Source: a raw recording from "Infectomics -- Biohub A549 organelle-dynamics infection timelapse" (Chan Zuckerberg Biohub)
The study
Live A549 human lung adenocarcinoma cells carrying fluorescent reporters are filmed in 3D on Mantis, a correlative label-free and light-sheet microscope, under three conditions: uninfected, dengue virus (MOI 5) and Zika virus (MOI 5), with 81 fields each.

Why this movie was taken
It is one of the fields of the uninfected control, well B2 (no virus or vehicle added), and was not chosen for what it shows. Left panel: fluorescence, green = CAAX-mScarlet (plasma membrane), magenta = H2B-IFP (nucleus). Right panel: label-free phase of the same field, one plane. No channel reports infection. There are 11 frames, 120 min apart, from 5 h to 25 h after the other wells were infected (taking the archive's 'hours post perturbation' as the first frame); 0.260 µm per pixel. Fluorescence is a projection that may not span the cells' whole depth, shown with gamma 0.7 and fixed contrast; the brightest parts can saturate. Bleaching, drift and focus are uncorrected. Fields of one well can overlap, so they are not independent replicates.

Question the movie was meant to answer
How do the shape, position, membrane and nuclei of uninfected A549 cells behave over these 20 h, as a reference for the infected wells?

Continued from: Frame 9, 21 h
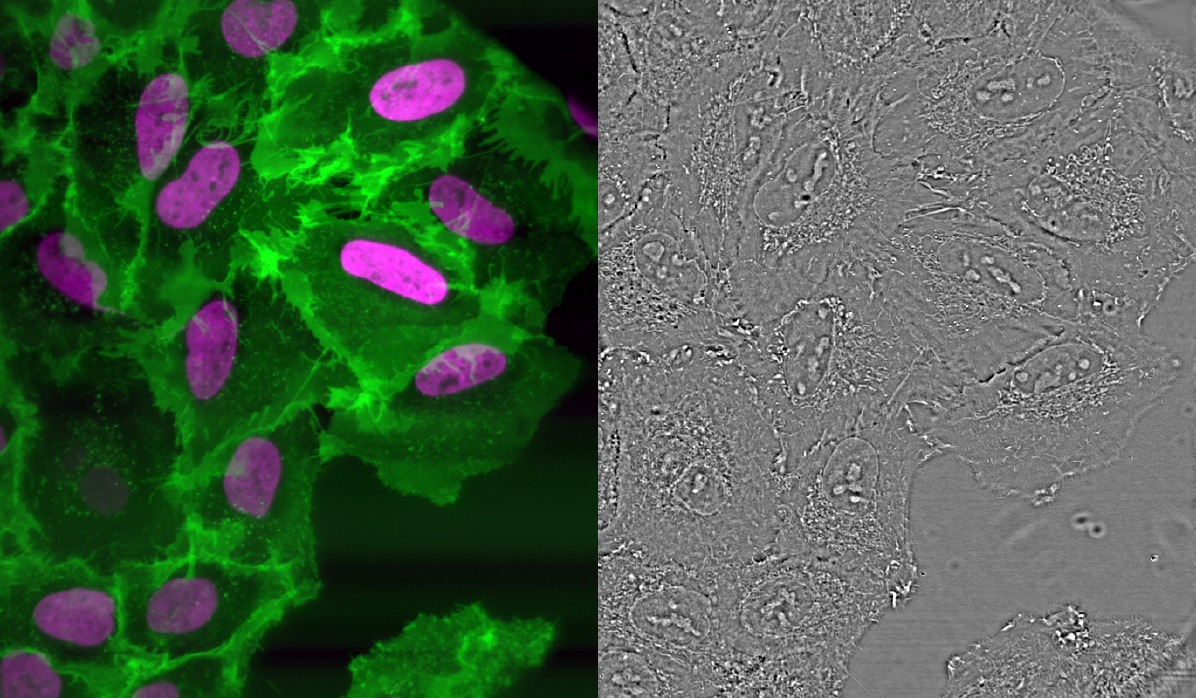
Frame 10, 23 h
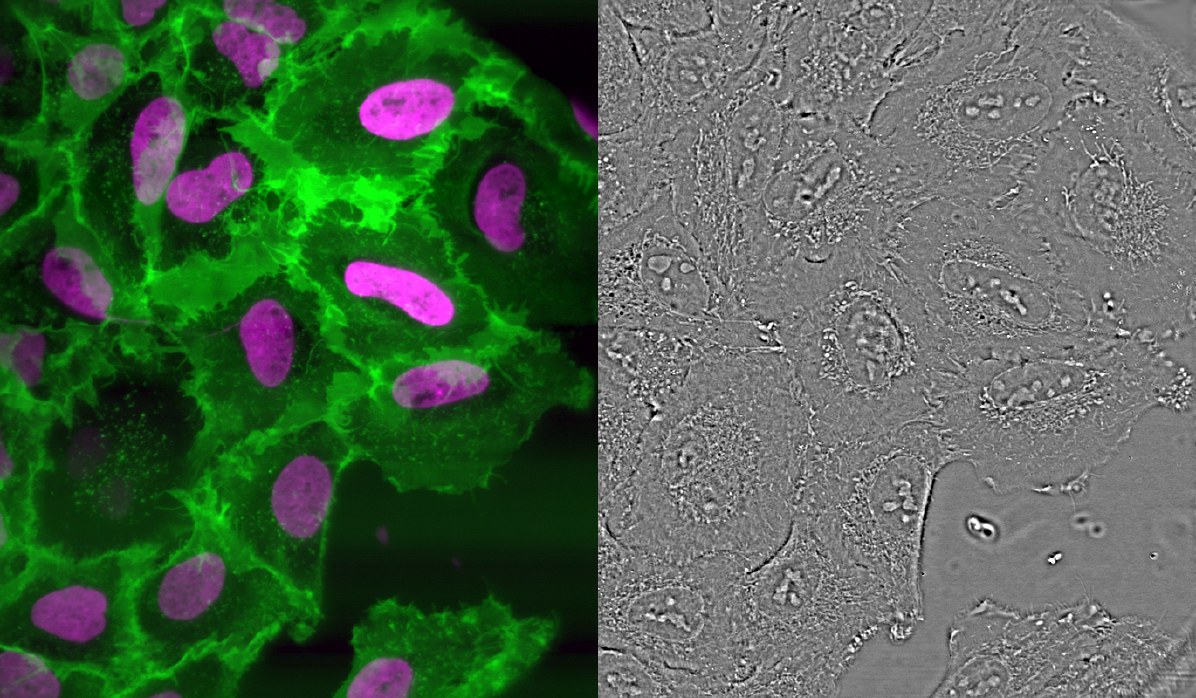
The inner cells are spreading outward and closing the contact that had opened at 21 h. Dense, folded membrane now fills most of the gaps between the upper and brightest-nucleus cells, probably through overlapping protrusions, although tiny holes remain. The former-notch cell's nucleus has moved back toward its free edge, which is again straight and phase-dense. The isolated cell has brought its nucleus into view, consistent with migration toward the sheet.

The chromatin bridge is lengthening again: the formerly rounded nucleus has moved away from the far inner one, to about 33 µm, and the H2B-positive thread has stretched with it, thin and faint in the middle but traceable from one nucleus to the other. The nucleus is smooth and egg-shaped, so any pull through the thread is not obviously deforming it.

The kidney-shaped inner nucleus is more deeply notched, and the brightest and outer upper nuclei have become curved, showing how quickly shape changes without virus. New specks in open space carry faint H2B-channel signal, possibly debris from a dead cell, but no death or mitosis is visible.

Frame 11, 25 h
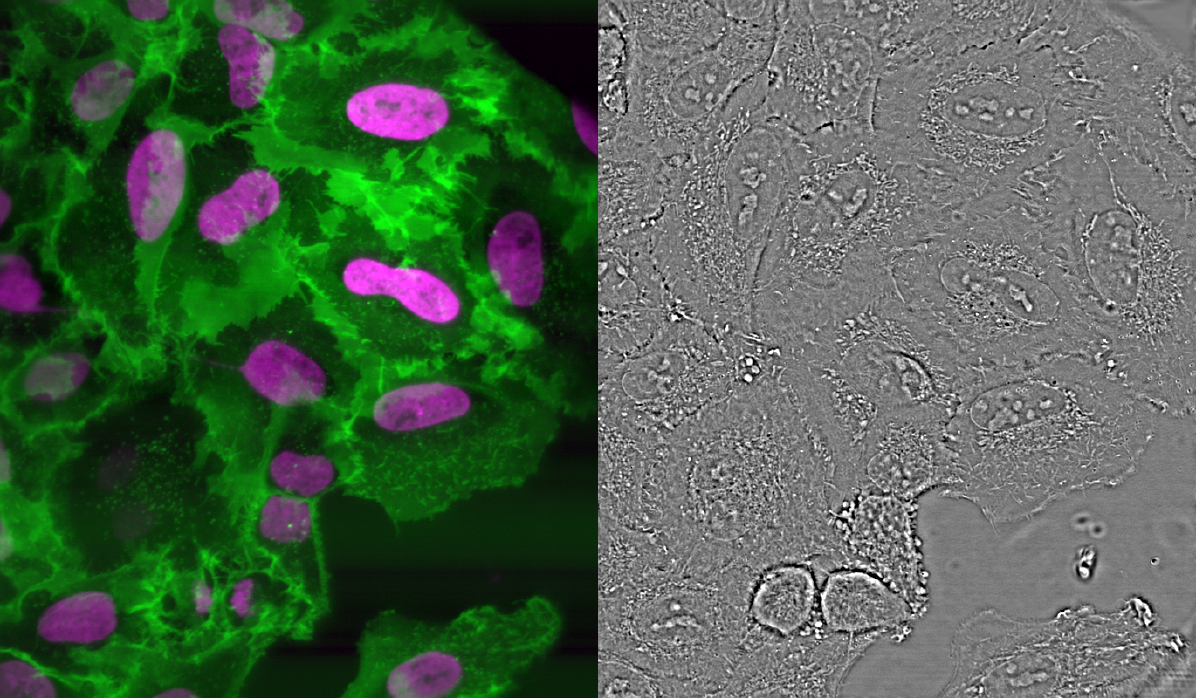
Two neighbouring cells have entered and largely completed mitosis since 23 h, giving this movie its first direct evidence of division. The cell below the former-notch cell is in late anaphase or telophase: two compact H2B masses face each other about 10 µm apart, and phase shows two rounded daughters pressed together, so cytokinesis is well advanced. The former-notch cell has probably divided slightly earlier. Two smaller, decondensed nuclei, each with nearly half its H2B signal and dense membrane between them, replace its single oval nucleus. One daughter looks flat while the other is still granular and raised, suggesting uneven re-spreading. Division clearly fits within one interval, making the hidden mitoses proposed at 7 h more plausible.

The bridged nuclei have moved rapidly apart, to about 54 µm. The far inner nucleus, now at the field's edge, keeps a long H2B-positive tail pointing at the thread of the formerly rounded one, which tapers toward it as if pulled. The thread's middle is too faint to tell a stretched bridge from one that has just broken.

The brightest nucleus has become waisted without condensing, so this is interphase deformation. The outer upper nucleus has straightened, and neighbours above have sealed most remaining small holes. Lobing, motility and division all belong to the uninfected baseline.

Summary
These uninfected A549 cells behave as a loose, motile epithelial sheet. Lamellipodia, probably actin-driven, spread cells over free space, contacts hold or release neighbours, and nuclei deform as cells move. At 5 h the sheet had a large internal gap and many lobed nuclei. By 7 h the gap had mostly closed, and two cells, the outermost and one lower in the sheet, had each been replaced by a pair of smaller nuclei sharing the H2B signal, probably through unseen divisions. From 9 to 13 h the sheet advanced, but contacts opened and re-formed within one or two intervals, leaving strands that are probably retraction fibres. By 15 h the margin had resealed and most nuclei were smooth ovals. From 17 to 23 h inner cells regrouped, their contacts opening and closing again. A chromatin bridge joined the lower pair of probable sisters from 9 h to at least 23 h. At 25 h one cell was in late anaphase or telophase and its neighbour had probably just divided. No apoptotic nucleus was seen.

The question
Partly answered. Cells reshape within 2 h, and margins alternate between broad lamellae and concave or straight, tense-looking edges (11, 15 and 21 h). Membrane folds, strands and small gaps come and go, although the sheet becomes more continuous overall. Nuclei lobe, smooth, elongate and indent without virus (5, 15, 23 and 25 h), and division occurs (25 h, probably also before 7 h), once with faulty segregation. Lobing, gaps, bridges or rounding alone therefore cannot indicate infection. However, this is one field of about twenty cells, sampled every 2 h, with some identities uncertain and projections that may miss tall cells. It cannot give rates of division or death, or show how infected cells differ.

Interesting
1. Nuclear lobing was commonest at 5 h (8 of 11 separable nuclei with solidity below 0.95), rare by 15 h (1 of 10) and partly returned by 25 h (5 of 11). Three other uninfected fields that do not overlap this one lacked this fall and return, so a well-wide cause such as handling is unlikely; local crowding or spreading is a better guess. I am confident that shapes change, less so about the cause. Myosin inhibition and lamin A/C staining would test it.

2. A chromatin bridge linked two probable sisters for at least 14 h, confirmed in an overlapping field. It reached nearly 60 µm at 11 h, shortened to about 22 µm by 17 h and was drawn out to about 54 µm at 25 h, when its continuity was uncertain. One bridged nucleus was constricted while the bridge was long and rounded as it shortened, which suggests pulling. In other human cells bridges last about 10 h on average, break through actomyosin force and rarely break when kept below 50 µm (PMC7347108), so its short length here may explain its survival. Confidence in the bridge is high, in the pulling low. Faster imaging, staining for BAF and γH2AX, and myosin inhibition would help.

3. One large cell has two dim nuclei, no visible border between them and many CAAX-positive puncta, probably endosomal. Binucleation is likely, through failed cytokinesis or fusion; low H2B signal could reflect weak reporter expression. DNA content, endosomal markers and tracking from plating could separate these.

